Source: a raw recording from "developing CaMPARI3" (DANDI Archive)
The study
CaMPARI is a fluorescent calcium sensor that violet light converts permanently from green to red while calcium is high. It also dims reversibly on binding calcium, the opposite sign to GCaMP. To develop CaMPARI3, the authors expressed CaMPARI1 and candidate variants in mice with viral vectors and compared them by two-photon imaging of the living visual cortex.

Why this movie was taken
It is one of many recordings made to compare variants. Variant 13 was delivered by retro-orbital injection of a PHP.N-capsid virus. Imaging was at 950 nm, 160 µm deep by the recording's name, during visual stimulation of unstored type and timing. Left: fluorescence, darker when calcium rises. Right: same area, fall below each pixel's 85th percentile in this clip, in noise units (1 black, 19 white), so dimming appears white. The clip runs 0 to 59.6 s in 150 frames, 0.4 s apart, each averaging 12 raw frames, with smoothing in time and space. It is a 172x172 px crop of a 512x512 field, enlarged 2-fold; no scale is recorded. Crop and excerpt were placed using the authors' traces, so are not a random sample. Motion and bleaching are uncorrected; noise, movement, bleaching, stray light or vessel shadows can also show on the right. No structures are labelled.

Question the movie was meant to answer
Does the variant's fluorescence change during the recording, and if so where, when and for how long?

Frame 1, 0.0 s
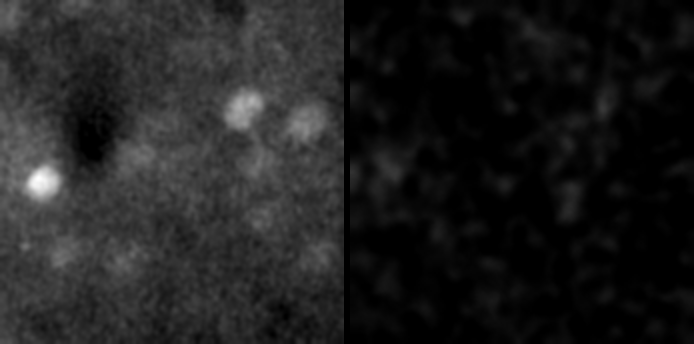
The movie shows neurons in the superficial visual cortex of a living mouse, at a depth that probably falls in upper layer 2/3. The virus, injected behind the eye, reached the brain through the blood, so each cell's sensor content depends partly on how many viral genomes it received. When a neuron fires, voltage-gated channels admit calcium. Calcium binds the sensor's calmodulin domain, which in CaMPARI grips a partner peptide and reversibly dims the green chromophore. Pumps and exchangers then clear the calcium and fluorescence recovers. The recording asks whether visual stimulation drives such dips in cells carrying variant 13.

Expression is sparse and uneven: one soma is very bright, a neighbouring pair is moderately bright, and several others barely rise above a diffuse glow that probably comes from fine dendrites and axons plus out-of-focus cells. Brightness alone cannot separate high expression from low calcium. The elongated dark gap beside the brightest cell contains no sensor and is probably a blood vessel or its shadow.

No soma is strongly dimmed now. The brighter member of the pair is, however, already somewhat below the level it can reach, with faint dimming over its brighter lobe, perhaps the tail of calcium from before the clip. A similar faint patch lies on the brightest cell, where slow drift is as likely. The other labelled cells give no sign of raised calcium, though small rises could be hidden in noise.

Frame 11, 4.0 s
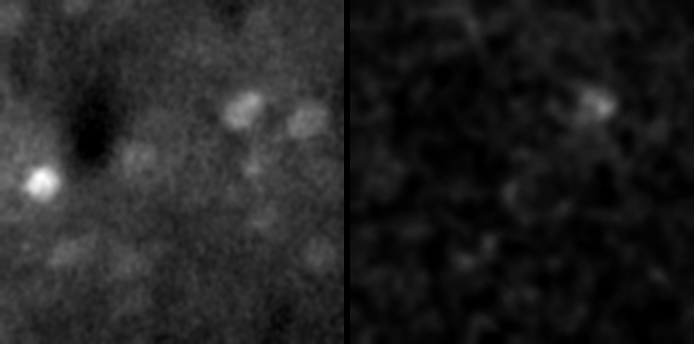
One neuron, the brighter member of the moderately bright pair, has probably begun a calcium rise. Its soma loses fluorescence against its own bright level. The dimming is faint at about 2 s, clear by 2.8 s and strongest now, when it covers more of the cell body. A build-up over about two seconds suggests repeated spikes adding calcium faster than pumps and exchangers remove it, though slow calcium binding by the sensor could also stretch the onset.

The very bright cell shows no dip, and the paired soma falls only as much as the tissue around it, which argues against bleaching or a general loss of light. It fits sparse, cell-specific firing, although the stimulus timing is unknown, so a visual drive cannot be assigned. The dimming is strongest over the lobe of the soma that is also brightest at rest, and the cells have not moved, so sensor content explains that unevenness better than a tissue shift. The neuropil has also begun to dim slightly, as it would if many fine dendrites and axons were taking up a little calcium. Fainter patches elsewhere are near the noise and do not identify other active cells.

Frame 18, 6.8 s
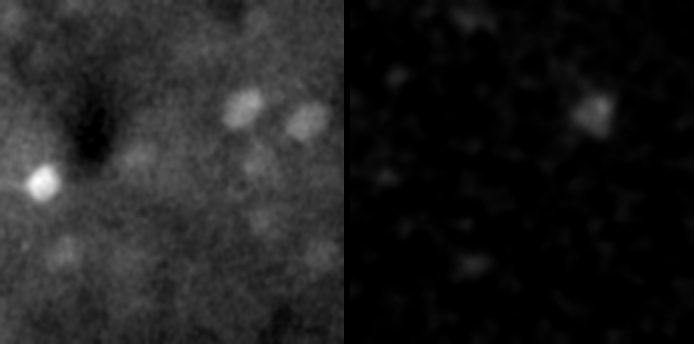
The active neuron passes its calcium peak and starts to recover. Dimming of its soma deepens until about 4.4–4.8 s, then weakens slowly, and the cell body still stands out at 6.8 s. Calcium is probably now being pumped out faster than spikes bring it in, and the sensor is releasing it and brightening again. Slow unbinding could prolong the tail, since CaMPARI1 lets go of calcium over about 3 s in purified protein (PMC6202339). Continued sparse firing would look the same.

Near the peak, faint dimmed extensions leave the soma, probably its proximal dendrites. The dimming fills the cell body as a roughly triangular patch, strongest over its brighter lobe, as a whole-cell response would.

The neuropil is also dimmest near 4.4 s, by about 3%, and brightens afterwards, so part of the soma's apparent recovery is shared with its surroundings. The brightest cell does not take part, so general light loss fits poorly, and calcium in many fine processes is possible.

A faint soma deep in the neuropil, below the vessel gap, dims beyond its surroundings from about 5.2 s, later than the active neuron. This is probably a weak calcium response in a second cell. The neighbour in the pair stays quiet.

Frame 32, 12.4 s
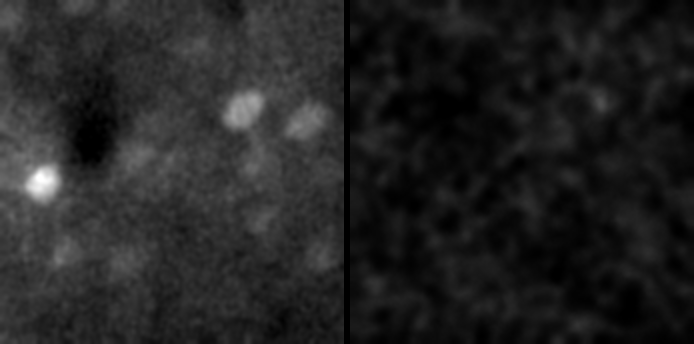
The active neuron finishes its first calcium transient and, in the last second, begins a second. Its soma is still dimmed at 7.6 s, only faintly at 8.8 s, and has recovered by about 9.6 s, consistent with calcium being cleared and the sensor letting go of it. The dip therefore lasts roughly 7 s, with about 2–3 s of build-up and a 4–5 s return. The last part of the decay is less certain, because the whole neuropil brightens until about 11 s.

From 11.6 s the soma dims again, losing about 12% by 12.4 s. The neuropil dims with it, by about 7%, while the brightest cell loses only about 2%. Uniform light loss or bleaching would not spare one cell in this way. Calcium entering many dendrites and axons together is more likely, as gratings are known to drive strong neuropil signals that are coherent across mouse visual cortex (PMC5519560). Blood-volume changes or a small focus shift could still contribute.

A thin process, probably a dendrite, emerges below the active soma as the first transient clears and fades as the second begins. Fading together with the soma suggests that it belongs to this neuron and takes up calcium too. The faint soma below the vessel gap brightened by about 10 s, as expected if its earlier dimming was calcium.

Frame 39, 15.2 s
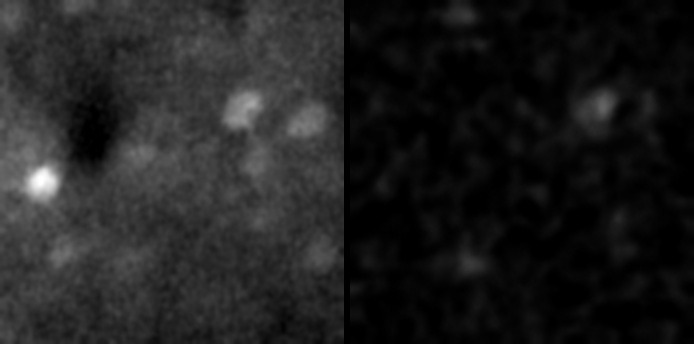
The active neuron's second calcium transient builds and passes its peak. Dimming fills much of its cell body by 13.2–13.6 s, is deepest near 14.0 s, stays strong to about 14.4 s and is weakening by 15.2 s. From its start near 12 s it needs a little under two seconds to reach full depth, a shorter build than the first, perhaps because a tighter spike burst loads calcium more quickly. It begins about 8 s after the first dip's steepest fall.

The neuropil is dimmest at about 12.8 s and brightens while the soma is still darkening. The brightest cell shows no matching dip and the paired neighbour only follows its surroundings, so the soma's response is its own. The earlier, briefer neuropil dip may be calcium in the axons and dendrites that drive these cells.

The thin process below the soma fades at the peak and is coming back by 14.4 s, before the soma recovers. Faster calcium clearance in a thin dendrite would do this, although a slight focus change cannot be excluded.

The faint soma below the vessel gap also dims beyond its surroundings, late as before, and remains dimmed. A second response in the same cell makes calcium likelier there. Another faint soma fades too, less clearly.

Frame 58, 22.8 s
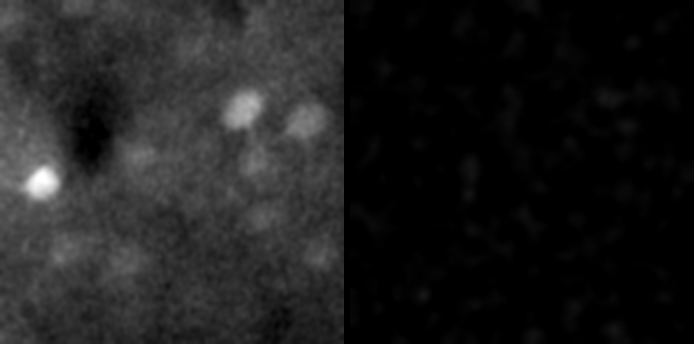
The active neuron ends its second calcium transient and then rests. Its soma is still dimmed at 16.4 s but has recovered by 17.6 s and reaches a high, steady brightness by about 19 s, as expected if calcium is cleared, the sensor releases it and the chromophore brightens. This dip lasts about 5.5 s in all. At half depth it is as long as the first, about 5 s, so the two loads were probably similar. The neuropil also brightens until about 18.4 s, which could hide a weak tail.

From about 20 s the neuropil dims again, but only by about 3%, and is lowest near 22 s. The active soma falls slightly further, by about 6%, with no strong dip on the map. If the neuropil signal marks a repeated visual drive, this one moved the active neuron little, although a small drift would look similar.

The faint soma below the vessel gap stays dimmed to about 16.4 s, after most neuropil dimming has gone, and brightens by 17.6 s. A delayed dip that outlasts the neuropil's points to calcium in that cell rather than to a change shared by the tissue. It overlaps the active neuron's transient, so common input could link the two.

The paired neighbour and brightest cell show no clear response.

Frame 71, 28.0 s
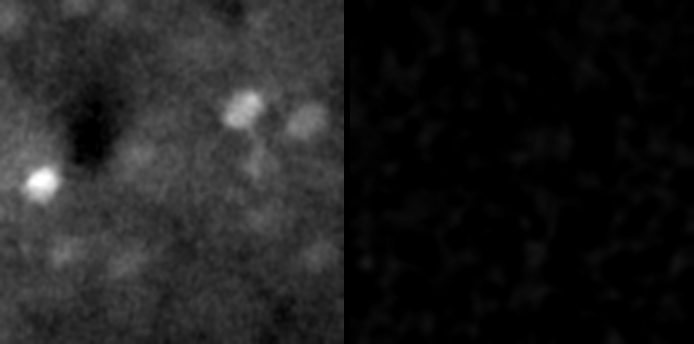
The neurons stay quiet through this interval. The active cell reaches its fullest brightness, about 25–26 s, with no clear dip in its soma, so it has now gone about 10 s since the second transient without a clear calcium response. Probably it fires little or not at all, and pumps and exchangers keep calcium near rest, although single spikes could be lost in the noise. Its lasting return to a bright level supports reversible calcium dimming over bleaching or permanent conversion, which would not recover within the same sensor molecules.

The thin process, probably this cell's dendrite, stays visible from the soma toward a fainter body below it and shows no dimming of its own, as expected while the cell rests. Whether it ends there or passes by is unclear.

Neuropil dimming nearly vanishes at 25.6 s and returns by 28.0 s as weak patches that outline no soma. The timing is suggestive, since the stronger neuropil dips so far began near 4 and 12 s and a weak one near 20 s, so another is due at about 28 s. Shared calcium in fine processes, driven at regular intervals, is a reasonable guess, though light or focus changes are not excluded by this small fall.

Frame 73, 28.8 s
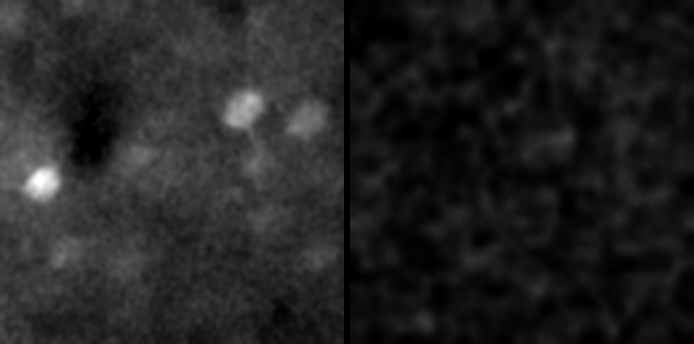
The neuropil dims again while the active neuron gives no response of its own. Between 28.0 and 28.8 s the diffuse glow falls by about 4%, and the active soma and its neighbour fall only by a similar fraction, with no dip filling either cell body. The thin process below the active soma keeps its contrast, so that neuron's calcium probably stays low.

This neuropil dip comes 16 s after the strong one near 12.8 s and about 24 s after the first, so the dips recur near multiples of 8 s. Regular timing favours a repeated drive, probably the visual stimulus, acting on many axons and dendrites together. In related CaMPARI work mice saw gratings for 4 s with grey intervals of 4 or 8 s (PMC9871923). The brightest cell also loses a few per cent here, so some shared light or blood-volume change cannot be excluded.

The faint soma below the vessel gap dims more than its surroundings. That suggests a weak calcium rise in this cell without one in the active neuron. One patch beside and slightly below the active soma stands out a little from the neuropil. It matches no visible soma, so it could be calcium in fine or out-of-focus processes, but it cannot be counted as a response.

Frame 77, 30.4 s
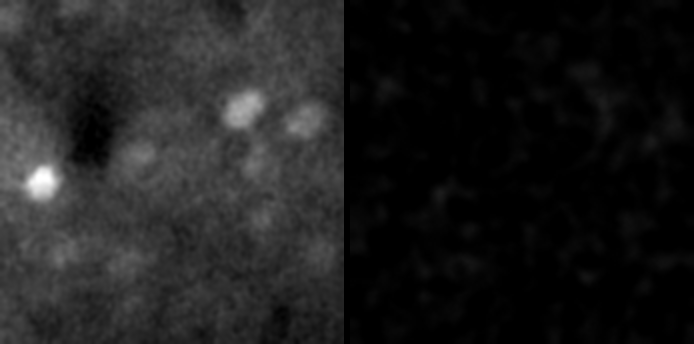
The neuropil recovers while the active neuron shows, at most, a weak calcium rise. Neuropil dimming lifts from 29.2 s and is mostly gone by 30.4 s, as expected if calcium leaves the fine processes that shared the dip.

The active soma does not follow. It stays slightly dim from 29.6 s as the tissue around it brightens, leaving it several per cent below its level at 28.0 s, and the thin process below it loses some contrast by 30.4 s. Soma and dendrite dimming together as the background recovers suggests a few spikes adding a little calcium. Visible dimming is faint, forming a strip on the side facing the neighbour rather than filling the cell body, so the response is uncertain. If real, it is much weaker than the first two.

The patch beside the active soma shrinks by 29.2 s and merges with the background by about 30 s. It behaves like the rest of the neuropil and identifies no separate cell.

The faint soma below the vessel gap is lowest against its surroundings at about 29 s and is recovering by 30.4 s. The paired neighbour and brightest cell show no clear dip.

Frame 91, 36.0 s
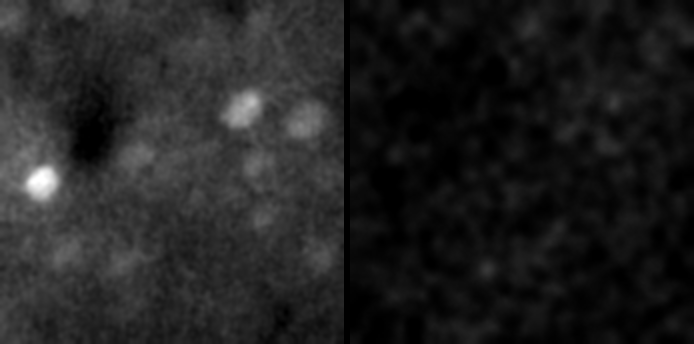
The active neuron rests through most of this interval and begins a third calcium transient at its very end. The faint dimming of its soma persists at 31.2 s and is gone by about 32.4 s, so any calcium rise there was small. By 35.2 s the soma is bright again, about 18 s after the second clear transient ended, so it has probably fired little and kept calcium near baseline.

From 32.4 to 35.2 s almost no dimming remains anywhere, and the thin process below this soma comes into view, reaching past the fainter body beneath it at 35.2 s. It therefore passes that body rather than ending there.

Between 35.6 and 36.0 s the soma loses about 7% of its fluorescence, the neuropil about 4%, and the process loses about half its contrast. Weak spots of dimming lie on the soma and below it. Calcium is probably starting to rise in the soma, its dendrite and the surrounding processes together. The timing fits, since 36 s falls again on the 8 s spacing of the earlier neuropil dips. A focus shift is a weaker explanation, because the cells keep their position and outline.

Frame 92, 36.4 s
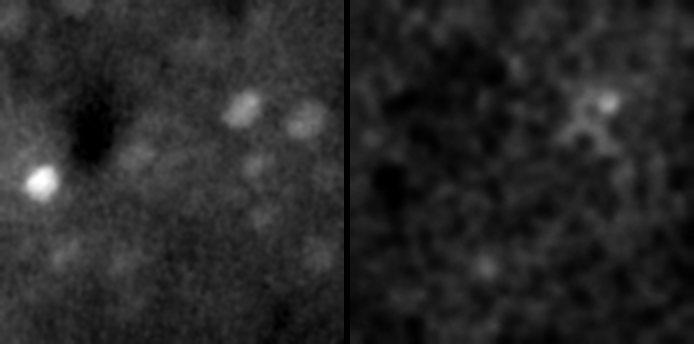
The active neuron's third calcium transient gathers pace after about 18 s without a clear dip. Within 0.4 s its soma dims most strongly over its brighter lobe and more weakly across the rest of the cell body. Two dimmed branches also extend below it, probably proximal dendrites. A short spike burst could do this, with calcium entering soma and dendrites together as action potentials spread back into the branches.

The neuropil dims too, and has now lost about 7% since 35.2 s. The active soma has lost more than twice that fraction, so its dip is not just background. Because the brightest cell shows no comparable fall, calcium in the shared mass of axons and dendrites explains the neuropil dip better than light loss. Both probably respond to the same drive, but only this soma responds strongly. The paired neighbour falls no more than its surroundings.

A spot over the faint soma below the vessel gap also strengthens slightly, as in earlier cycles. It is still weak, so a response in that cell is only beginning to show.

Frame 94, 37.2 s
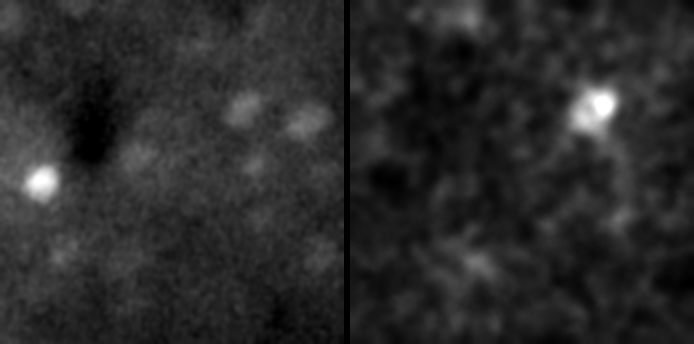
The active neuron's third calcium transient is now near full strength and is the deepest so far. Most of the cell body dims strongly by 36.8–37.2 s, and its fluorescence falls by nearly 30% from its resting level. This build of about 1–1.5 s probably reflects a strong spike burst adding calcium faster than pumps remove it.

The neuropil reaches its own minimum at 36.8 s, about 8–9% down, and then holds while the soma goes on darkening. The paired neighbour falls only in proportion to the tissue around it, and the brightest cell hardly changes, so shared light loss cannot explain the response. The brighter lobe of the soma shows the most dimming, but both lobes lose a similar fraction of their fluorescence, as expected for calcium throughout the cell body.

A thin dimmed line curves from below the soma past the body beneath it, along the course of the process seen earlier. Calcium is probably rising along this dendrite as spikes back-propagate.

The faint soma below the vessel gap fades beyond its surroundings, with a dimmed patch over it. Its repeated dips make a calcium response in that cell probable, though it is small.

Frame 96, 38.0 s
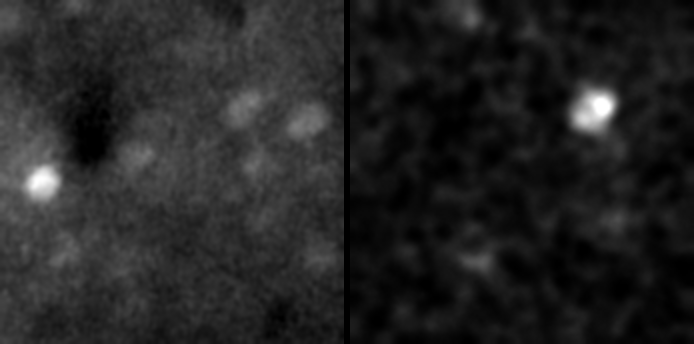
The active neuron holds its third calcium transient near its peak. Its soma stays strongly dimmed at 37.6 s and is deepest against its surroundings at about 38.0 s, so calcium entry and removal are probably close to balance, although slow unbinding from the sensor could also hold the signal up. Dimming lifts from the neuropil over the same 0.8 s while the soma keeps its dip, which is strong evidence for a response in this cell rather than shared light loss. Two unequal parts of the soma remain dimmed, so calcium is raised across the cell body and not only in its brighter lobe.

The curved dimmed line below the soma shrinks to a short stub by 37.6 s and is barely visible at 38.0 s. Thin dendrites are known to clear calcium faster than somata because they have more membrane per volume, which fits this order. The line fades together with the background, however, so dendritic clearance is likely but unproven.

The patch over the faint soma below the vessel gap persists as the neuropil brightens, so it too outlasts the shared dip. The paired neighbour stays quiet.

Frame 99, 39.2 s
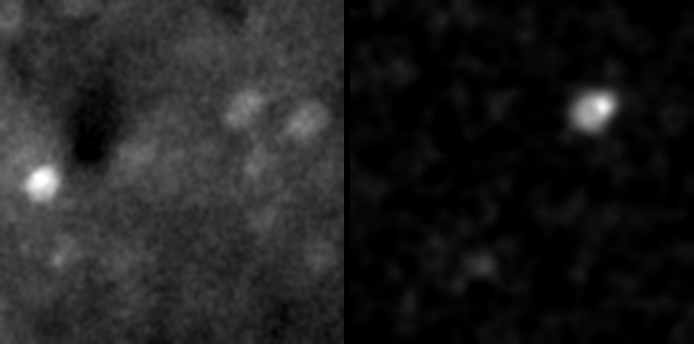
The active neuron has passed the peak of its third calcium transient and begins a gradual recovery. Its soma is still strongly dimmed at 38.4 s, then both parts of it ease through 38.8 and 39.2 s. The strongest spot, over its brighter lobe, shrinks, and the rest fades to an even oval that fills the cell body. Calcium removal now probably exceeds entry, so sensor molecules release calcium and brighten. Slow unbinding or a few remaining spikes could explain why much of the dip persists about 3 s after onset.

Neuropil dimming almost disappears over the same 1.2 s. Measured against this brightening background the soma still recovers only slightly, so its calcium response outlasts the shared dip by several seconds. The paired neighbour and brightest cell remain quiet.

The weak patch over the faint soma below the vessel gap fades on the map, yet this soma stays dim relative to its surroundings, as a weak calcium response there would.

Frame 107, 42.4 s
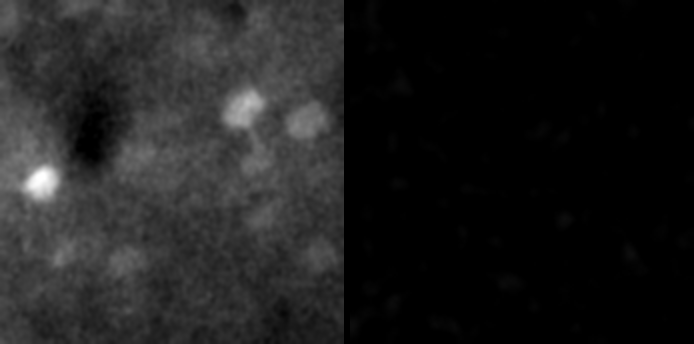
The active neuron ends its third calcium transient. Its soma is still strongly dimmed at 39.6 s, much less so by 40.4 s and only faintly at 41.2 s; by 42.0 s it is back near its resting brightness. Pumps and exchangers have probably brought calcium close to baseline, letting the sensor release it and brighten. This dip lasts about 6 s, with a rise of about 1–1.5 s and a return of about 4 s. Slow unbinding may set part of that return.

Neuropil dimming is nearly gone by 40.4 s while the soma's dip lasts about a second longer, so the tail belongs to this cell. The thin process below it has regained most of its contrast by 40.0 s, when the soma has recovered only about a quarter of its dip. This order fits calcium clearing faster from a thin dendrite than from the cell body, though a small focus change could assist it.

The faint soma below the vessel gap recovers gradually against its surroundings and is bright again by 42.4 s. Its slow return, like the active neuron's, makes calcium the better explanation, and it probably responded to the same event.

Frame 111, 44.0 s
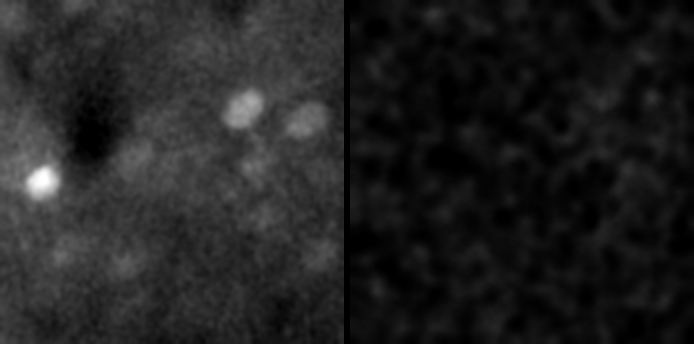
The active neuron rests briefly after its third transient and then starts a fourth. Its soma keeps its recovered brightness until about 43.2 s, with calcium probably near baseline. By 44.0 s it has lost about 7%, more than the neuropil's 5%, and faint dimming lies over its brighter lobe. This is only the start of a rise, and from this moment alone it would be uncertain.

The neuropil dims in the same 0.8 s, about 8 s after the onset near 36 s and so on the same spacing as the earlier dips. Several faint somata and the thin process below the active cell fade with it. A repeated drive reaching many axons and dendrites at once, probably the visual stimulus, fits this regular timing better than chance focus or light changes.

The faint soma below the vessel gap is among them, fading beyond its surroundings by 44.0 s. Its dimming again coincides with the start of the active neuron's transient, which supports shared input.

A weak spot lies at the upper edge of the paired neighbour. It does not fill that cell body, so noise or surrounding neuropil is more likely than firing.

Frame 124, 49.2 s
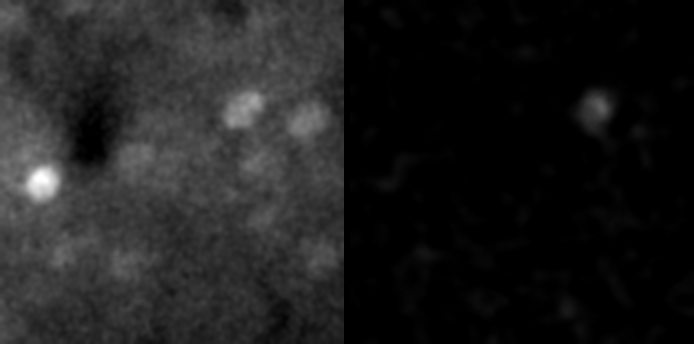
The active neuron runs through most of its fourth calcium transient and begins to recover from it. Its soma is dimmed by 44.8 s, strongly so by 45.6 s, stays near that level to about 48.4 s and is clearly weaker, though not recovered, at 49.2 s. A rise of about 1.5 s followed by a plateau of about 3 s suggests that repeated spikes kept replacing the calcium being pumped out. Slow unbinding alone is less likely, because the dip shrinks quickly once the plateau ends. About 4 s of raised calcium would also suit the 4 s gratings used in related CaMPARI recordings (PMC9871923).

The soma's dip persists while neuropil dimming eases by 46.8 s, returns weakly near 48 s and then falls almost to nothing, so the response belongs to this cell.

Clear onsets near 4, 12, 36 and 44 s are all separated by multiples of 8 s, with the cycles near 20 and 28 s giving little. A visual stimulus repeated about every 8 s, with this neuron preferring some versions of it, would explain the pattern, although stimulus times were not stored.

The faint soma below the vessel gap dims with the onset and recovers from about 46.4 s, another probable weak response. The paired neighbour and brightest cell show no clear one.

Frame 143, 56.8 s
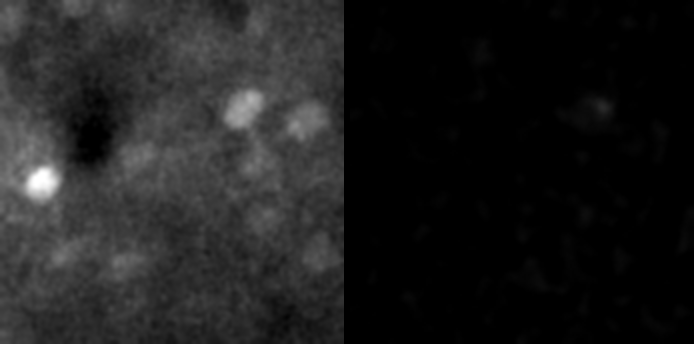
The active neuron clears its fourth calcium transient, rests briefly, then produces a weaker fifth. Its soma has recovered by 50.4 s, so the fourth dip lasts about 6 s. The return takes only about 2 s from the end of the plateau, so the sensor can release calcium that quickly.

The soma dims again from 52.0 s, together with the neuropil and 8 s after the fourth onset. It dims in two steps, one reached at about 52.8 s and a deeper one at 54.8–55.2 s, with slight relief between. The neuropil shows the same two steps, but its second is the smaller, while the soma's is the larger. Subtracting the surroundings leaves a soma dip of about a quarter, compared with more than a half for the third transient. Two groups of spikes within one stimulus could do this, adding less calcium than a sustained burst.

By 56.8 s only a faint dip remains and the process below the soma regains contrast, so calcium is probably being removed from soma and dendrite. The fifth dip is smaller than the others but is still a response of this cell.

The faint soma below the vessel gap dims only briefly, near 53 s. The paired neighbour and the brightest cell show no clear matching dip.

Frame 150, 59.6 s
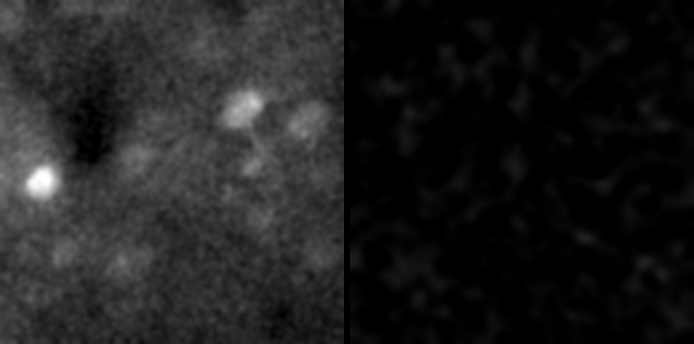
The active neuron finishes its fifth dip and returns to rest. Only a small spot of dimming remains on its soma at 57.2 s, a trace at 57.6 s and none by 58.4 s, so this dip lasted about 6 s and calcium is probably near baseline again.

The process below the soma sharpens through 58.8 s and appears to fork, with a faint strand toward the paired neighbour. Because it has faded with the active soma's stronger dips and returned with its recoveries, it is most likely that cell's dendrite, and the strand may only cross it. By 59.2–59.6 s weak dimming returns to the neuropil while the active soma shows no clear dip. This is close to the next 8 s step, but the clip ends too soon to tell whether another shared response has begun.

Across the clip, variant 13 reports four clear reversible dips and a weaker fifth in one neuron, each about 5–7 s long. A faint soma below the vessel gap probably responds weakly, and the neuropil dims about every 8 s. The paired neighbour and brightest cell never clearly respond. The regular timing points to a visual drive, which unrecorded stimulus times leave unconfirmed.

